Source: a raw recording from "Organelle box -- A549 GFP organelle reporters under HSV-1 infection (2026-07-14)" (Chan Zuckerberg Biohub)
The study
Live A549 human lung adenocarcinoma cells, each well carrying one GFP-tagged organelle marker, are left uninfected or infected with mCherry-tagged herpes simplex virus 1 at MOI 3 and imaged on a spinning-disk confocal every 3 hours.

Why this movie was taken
It is one field of the uninfected control (well A4), one of 18 control fields for this marker, to set beside 32 infected fields; nobody chose it for what it shows. Top left: GFP-tagged MAP1LC3B, a marker for autophagosomes, as a maximum projection that may not span the cells' whole depth. Top right: label-free phase, one plane. Bottom left: the channel for the virus's mCherry, one plane; no virus was added here. Bottom right: Hoechst (DNA), one plane. There are only 7 frames, at 0 to 18 h after virus was added to the infected wells, so cells can move, divide or detach unseen between frames. Scale 0.351 µm per pixel. Fluorescence is shown with gamma 0.7 and fixed contrast; the brightest parts can saturate. Bleaching, drift and focus are not corrected.

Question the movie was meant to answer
Without virus, how do the MAP1LC3B signal, the cells and their nuclei look over 18 h, and does anything change?

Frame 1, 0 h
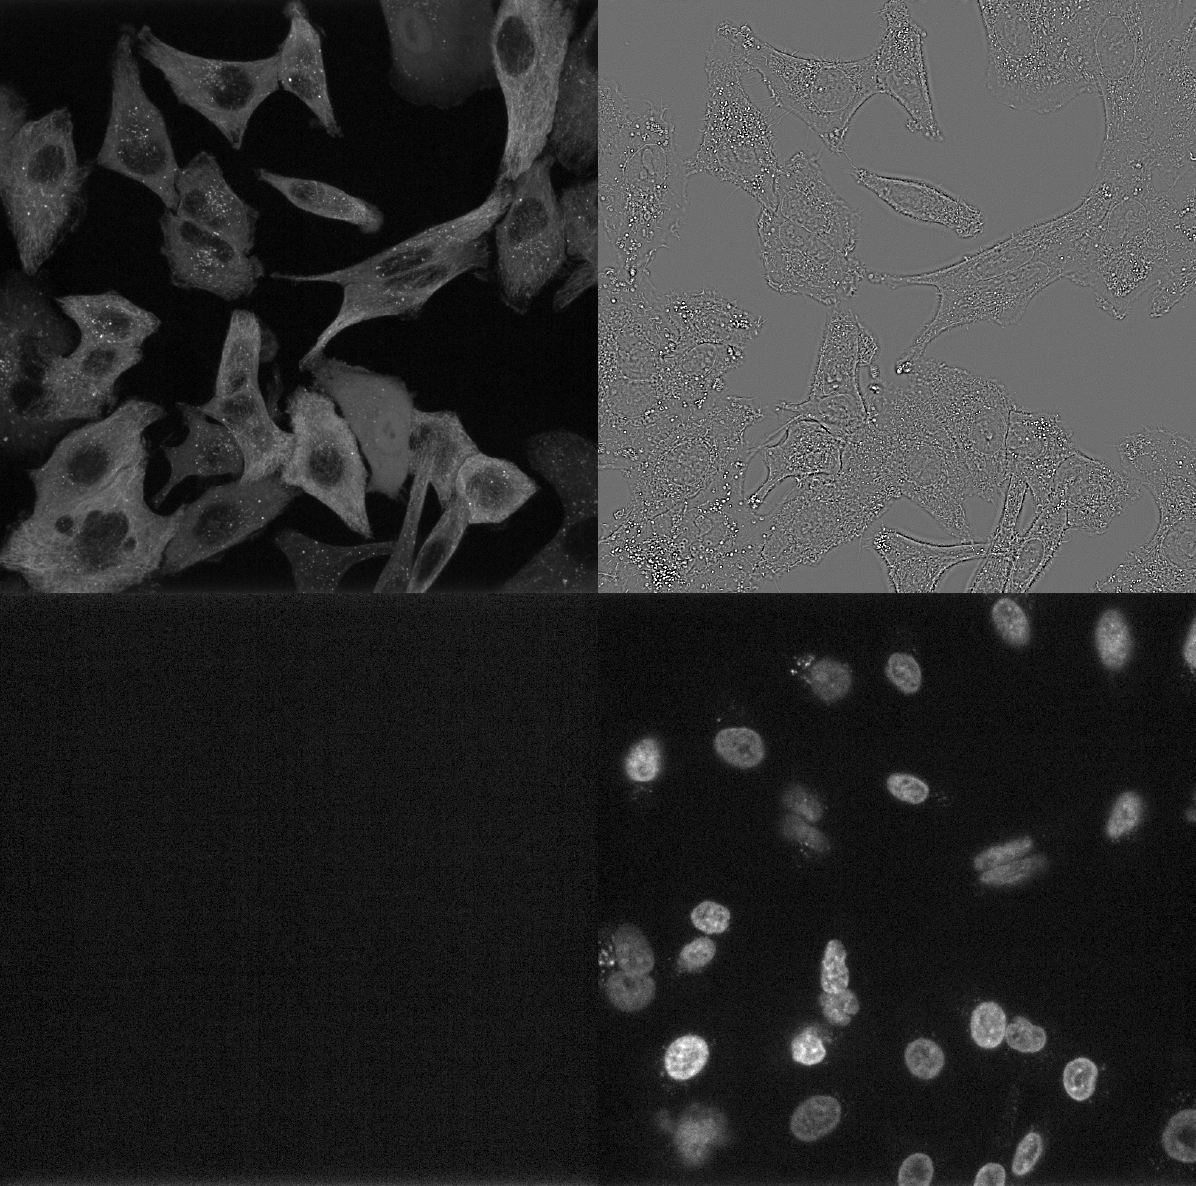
These are A549 lung carcinoma cells carrying GFP-LC3B, the marker of a recycling pathway that runs at a low level even in fed cells. LC3B normally exists as a soluble pool; when a phagophore forms, some of it is attached to phosphatidylethanolamine in the membrane, so autophagosomes appear as dots until they fuse with lysosomes. In other work HSV-1 ICP34.5 binds Beclin 1 and can restrain this pathway, although several cell types kept basal autophagy mostly unchanged during productive infection [PMC4403807]; the virus also reorganizes host chromatin. These uninfected cells show what happens without it.

At the start, autophagy looks basal: most LC3B is diffuse in the cytoplasm, with small scattered puncta in many cells. Puncta count alone cannot separate autophagosome formation from slow clearance. Reporter level differs between cells, and most nuclei hold less LC3B than the cytoplasm. Two large dim cells do the reverse, with about 1.1 to 1.3 times more in the nucleus.

The cells are spread or spindle-shaped, attached and subconfluent, with room to migrate and divide. Their nuclei are interphase-like, with textured chromatin and no clear mitotic figures. Several lie in close pairs, some apparently within one cell, and one large vacuolated cell has an irregular nucleus. Hoechst specks beside some nuclei are probably dye in lysosomes. The virus channel is empty, as expected.

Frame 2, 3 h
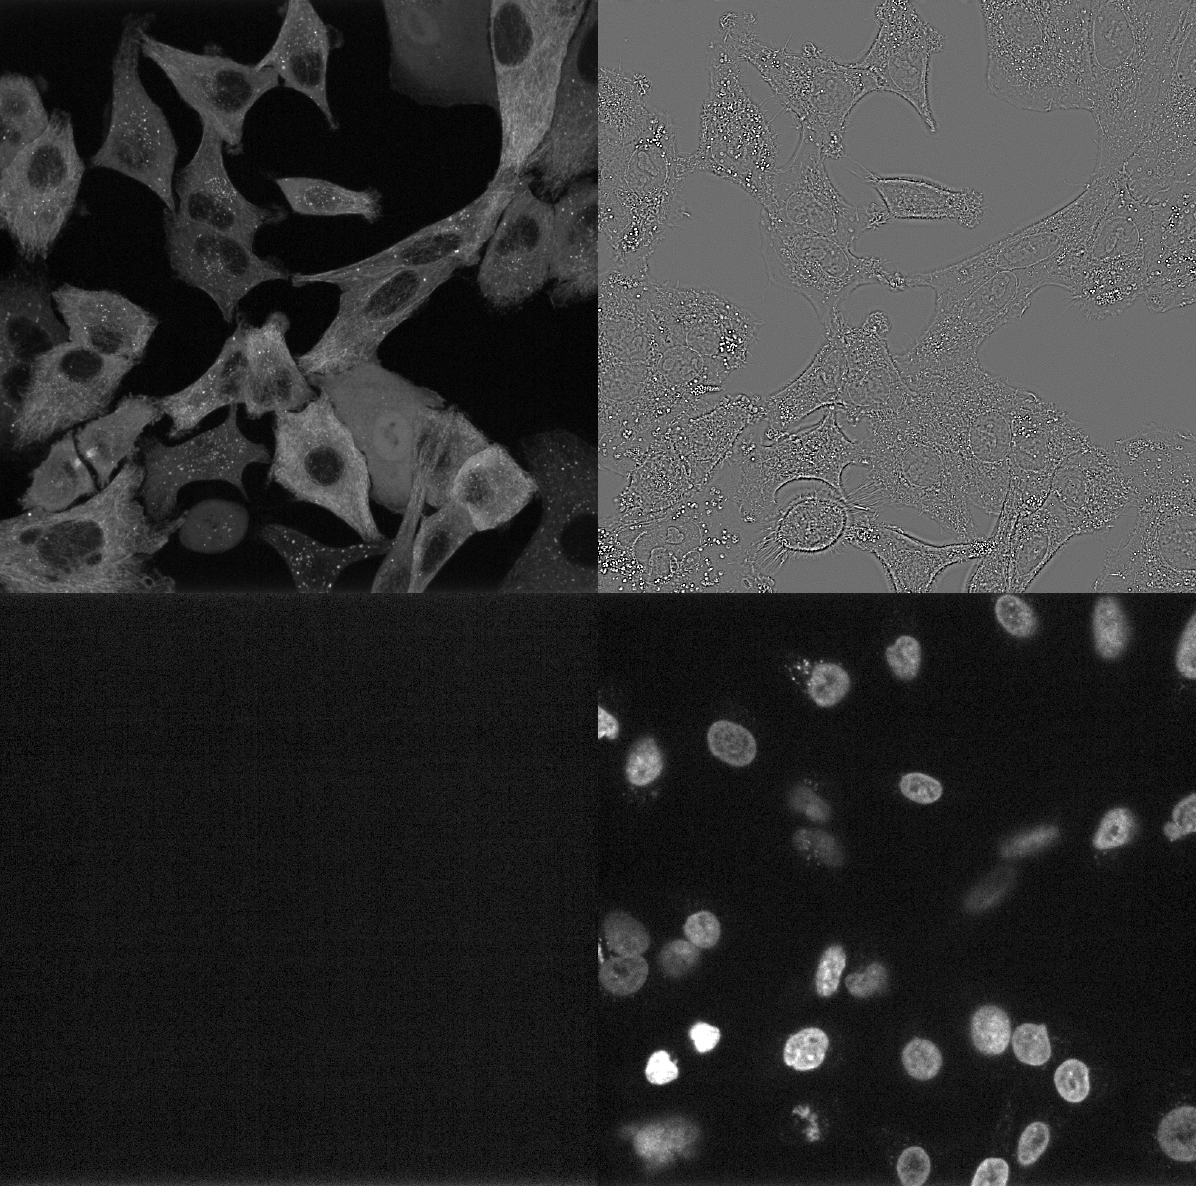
Two cells have moved through division, so this uninfected population is cycling. The cell above the vacuolated one has been replaced by two daughters with small, very bright, condensed nuclei, as expected in telophase or early G1. GFP-LC3B is concentrated on both sides of the cleft between them, probably on the microtubule bundles flanking the midbody, since LC3 can bind microtubules. A neighbour has rounded up, held by retraction fibres, with irregular condensed chromosomes that suggest prometaphase. Its LC3B is nearly even throughout, as expected once the nuclear envelope breaks down, and only a few puncta remain.

Elsewhere cells have migrated and changed shape. One close pair of nuclei has separated into two distinct cells, so that pair was not evidence of a binucleate cell. Puncta are more conspicuous in several cells, including the small spindle cell and two dim ones, but others look unchanged; more autophagosomes could mean faster formation or slower clearance. The virus channel remains empty.

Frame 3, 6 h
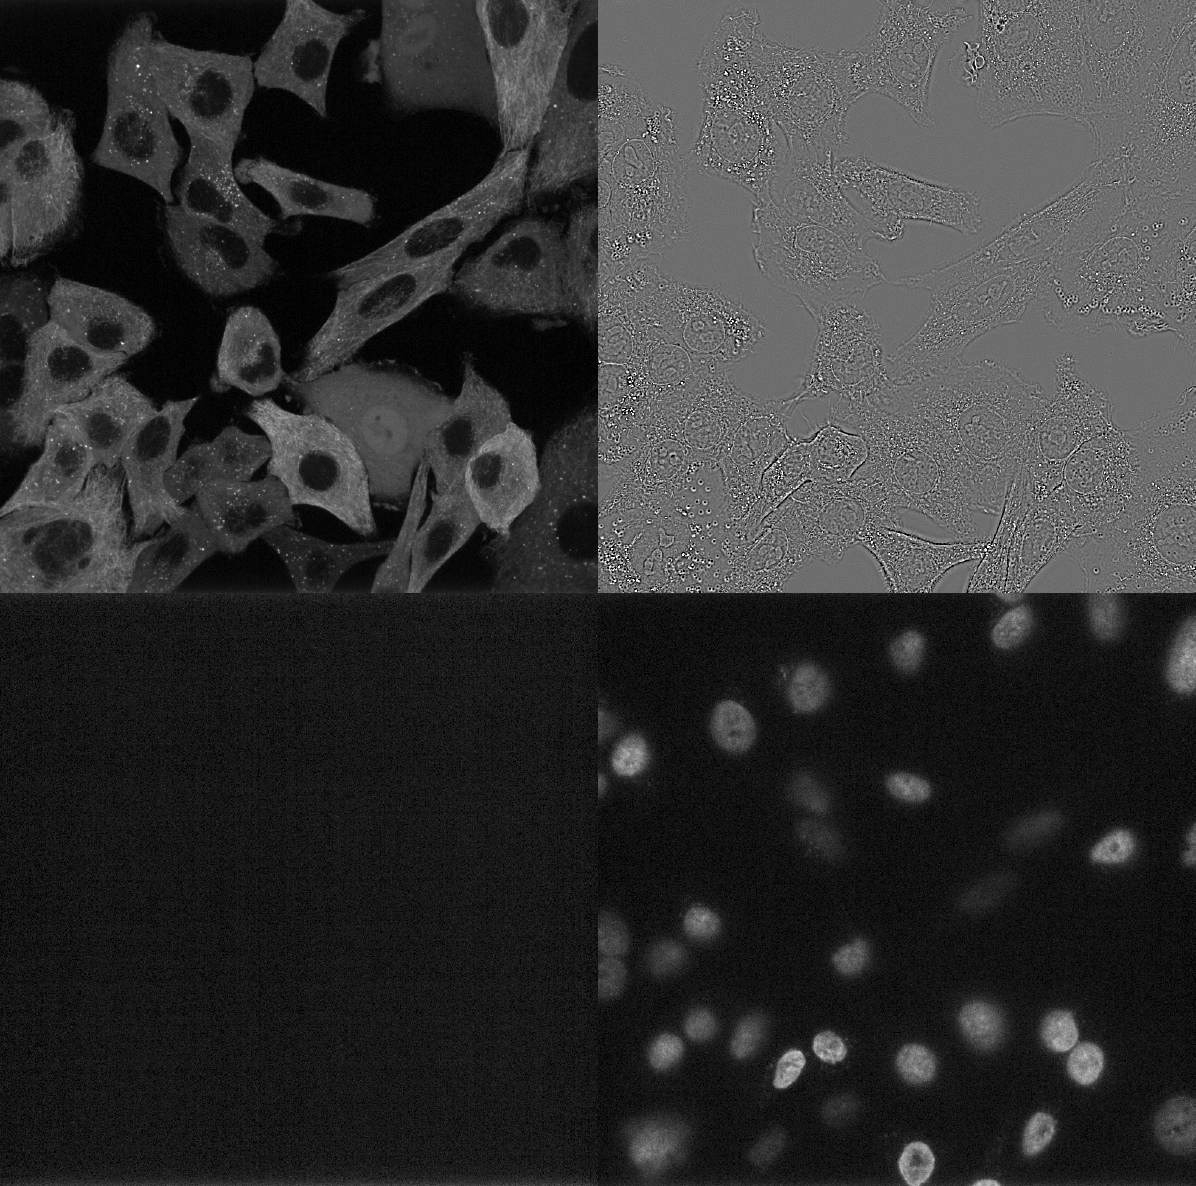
Cell division has carried on, and the first daughters have left mitosis. The two telophase cells above the vacuolated cell have respread, with decondensed, rounder nuclei and LC3B again excluded from them, as expected once nuclear envelopes and transport are restored in G1. The concentrated LC3B at their cleft is gone, fitting a transient midbody association. Beside them, the prometaphase cell and its dim, punctate neighbour have been replaced by four nuclei, so both probably divided, although the 3 h gap leaves the pairings uncertain. One pair is small and Hoechst-bright with tight borders, probably the newer daughters.

A spindle cell near these daughters probably migrated from the central pair, where one nucleus now remains. Puncta are less conspicuous in the small spindle cell, now more spread, but persist elsewhere; this argues against a sustained population-wide autophagy rise. Softer chromatin texture probably reflects focus. The virus channel remains empty.

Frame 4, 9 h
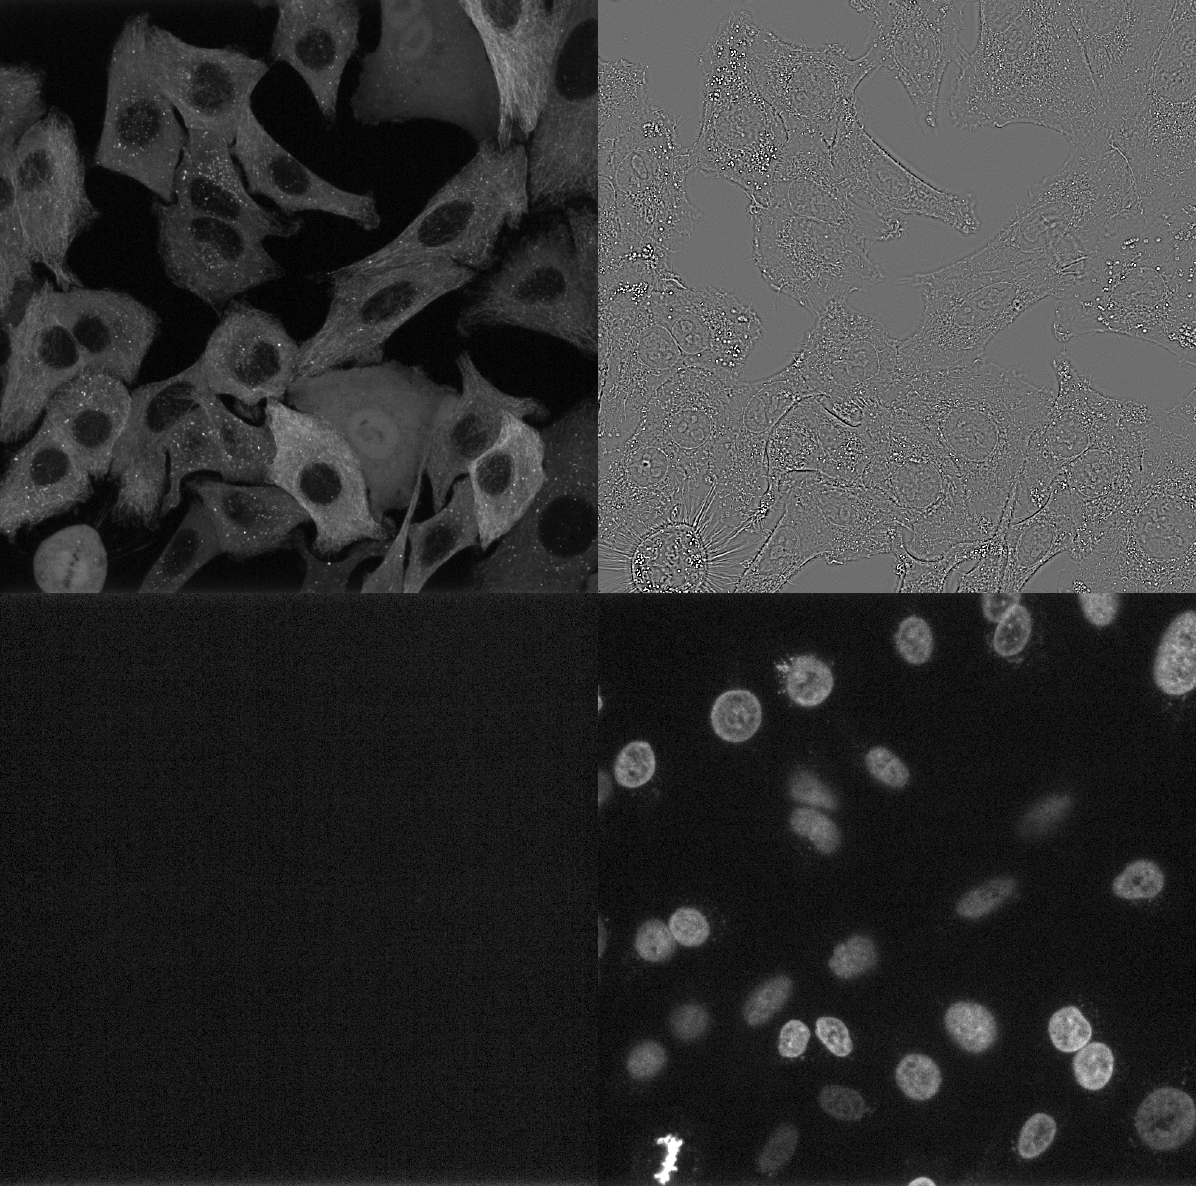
Cycling continues: the large vacuolated cell with the irregular nucleus has entered mitosis and reached metaphase or late prometaphase. It has rounded up on retraction fibres, and its chromosomes form a compact, very Hoechst-bright plate with ragged edges, so a few may still be aligning. GFP-LC3B is almost even through the cell except where chromosomes exclude it, and its puncta and fibrous pattern are largely gone, as in the earlier mitotic cell. In other work autophagosome synthesis is repressed at mitotic onset, although LC3 puncta alone cannot prove this [PMC7138195]. Its odd nucleus did not prevent entry into division; whether it segregates normally is unknown.

The newer, small-nucleus daughters have flattened and spread. Their nuclei are about as Hoechst-bright as at 6 h but somewhat larger, from roughly 100 to 125 µm² each, consistent with G1 growth. They remain punctate, so autophagic structures persist after division. The rounded cell beside the large dim one has also respread. Two neighbours' nuclei now lie side by side, but they were in separate cells at 6 h. Elsewhere puncta and reporter levels show no common rise. Sharper chromatin supports focus as the cause of the earlier softening. The virus channel remains empty.

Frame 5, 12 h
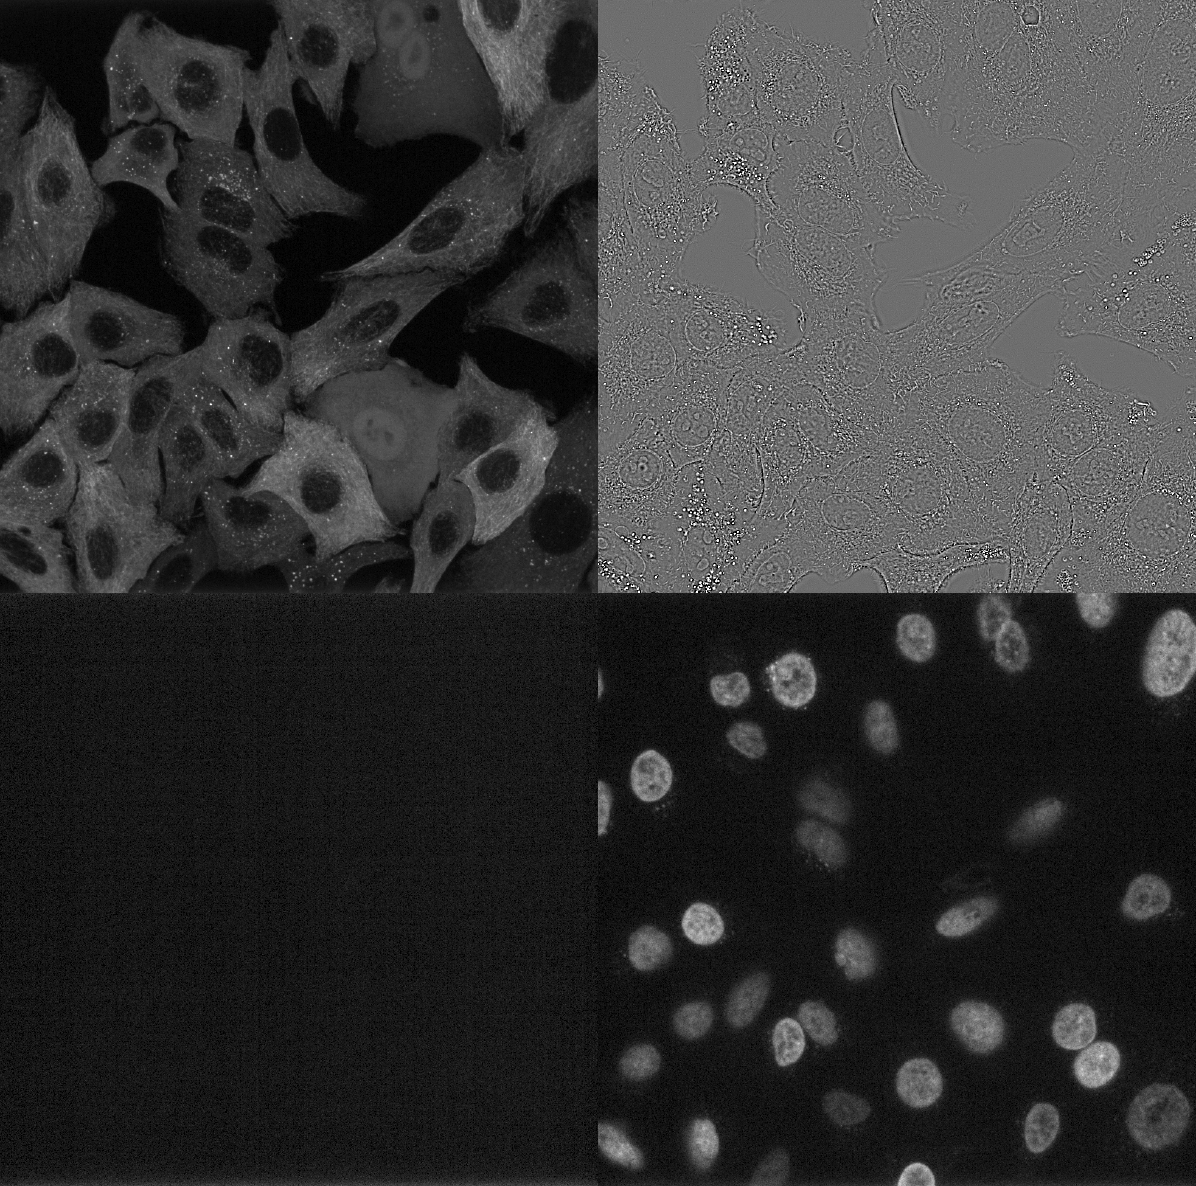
Division has produced four new cells, and the metaphase cell finished within 3 h: its place is taken by two spread daughters. Each has one compact nucleus of similar visible size, one of them at the edge of the field, so no gross imbalance in chromosome segregation is seen, although small errors would not show. LC3B is excluded from both nuclei and its fibrous cytoplasmic pattern is back, as expected when envelopes re-form and interphase microtubules reassemble.

The punctate cell near the top left probably divided unseen: two small nuclei of about 120 to 130 µm² replace its one large round nucleus of about 270 µm². Granules fill both of its daughters, and many are also present in the metaphase cell's daughters, so this material was shared at division. Both granular daughters carry only a few small LC3B puncta, slightly more conspicuous in the upper one; they may be inherited or newly formed.

The side-by-side nuclei at the left now sit in clearly bordered cells, so they were neighbours. The earlier small-nucleus daughters have larger nuclei, fitting growth through G1. Puncta still vary from cell to cell without a common shift, consistent with basal autophagy. The virus channel remains empty.

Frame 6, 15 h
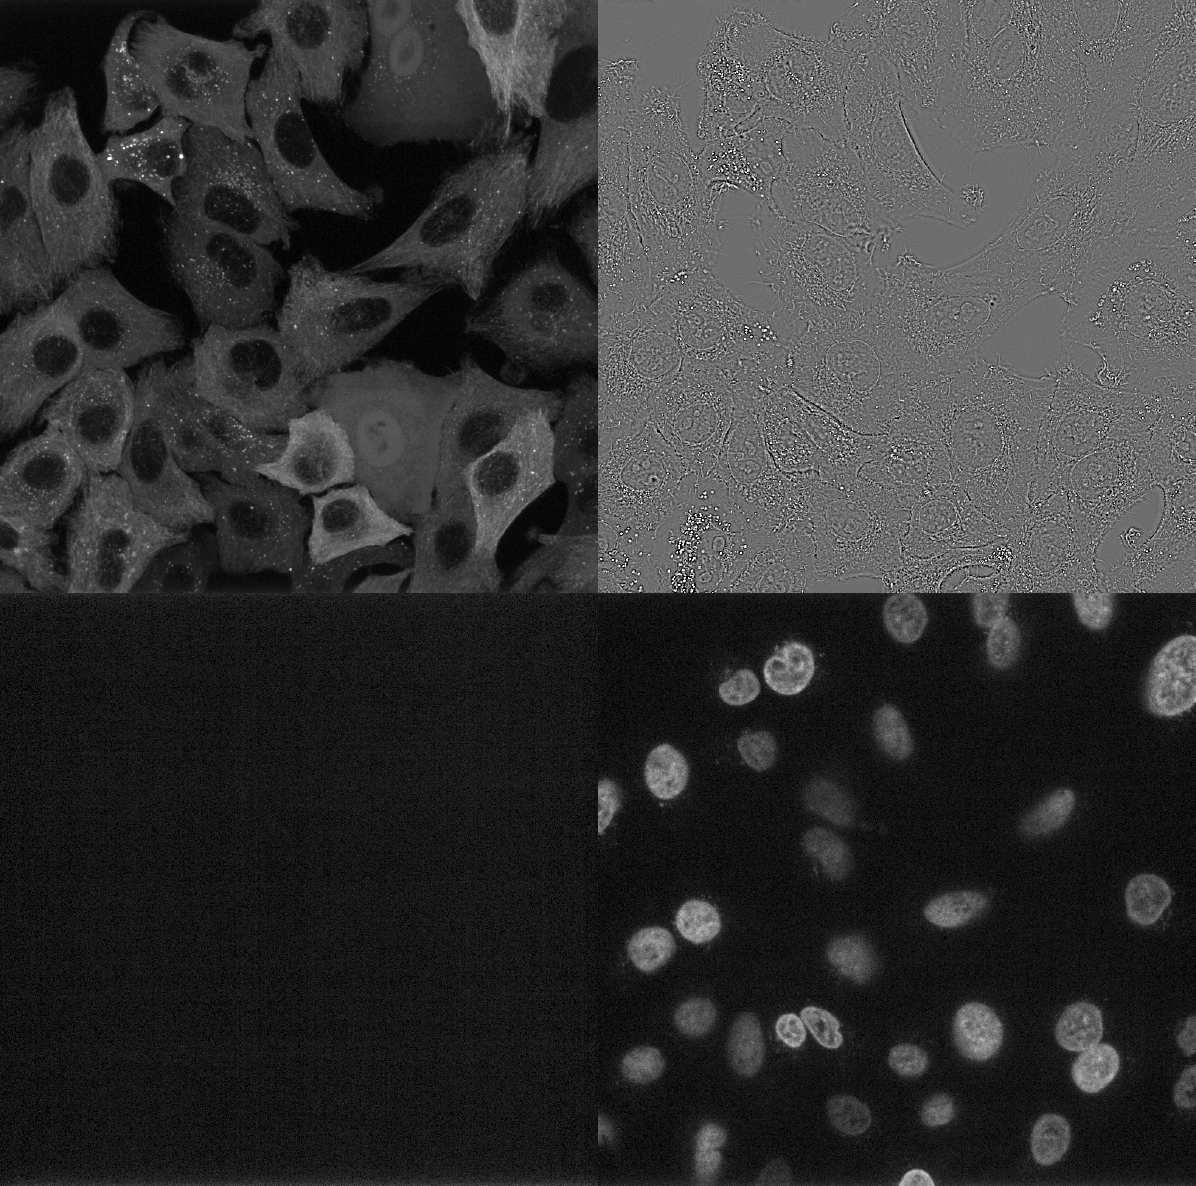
Division continues: the brightly LC3B-labelled cell beside the large dim one divided unseen and is replaced by two smaller, similarly bright cells, each with one compact nucleus excluding LC3B. Their similar brightness fits a shared reporter pool. At the right edge, the large pale nucleus has gone and two smaller ones have appeared, probably another division, though migration from outside the field is possible.

The clearest LC3B change is local. The lower granular daughter near the top left now carries large, very bright LC3B puncta, covering about 33 µm² where almost none were this bright at 12 h, and its sister rises from about 4 to 21 µm². Autophagosomes may be forming faster or clearing more slowly, or LC3 may be joining the granules' membranes. Most other cells show no comparable rise.

Next to them, a nucleus has become deeply indented, with LC3B in the cleft, so cytoplasm probably fills it. In the dim lower cluster, the two nuclei that were small daughters at 6 h remain close together; one is round and compact in this plane, the other elongated with a notched edge. Squeezing by neighbours or a different focal section could explain this, and neither is fragmented. The virus channel remains empty.

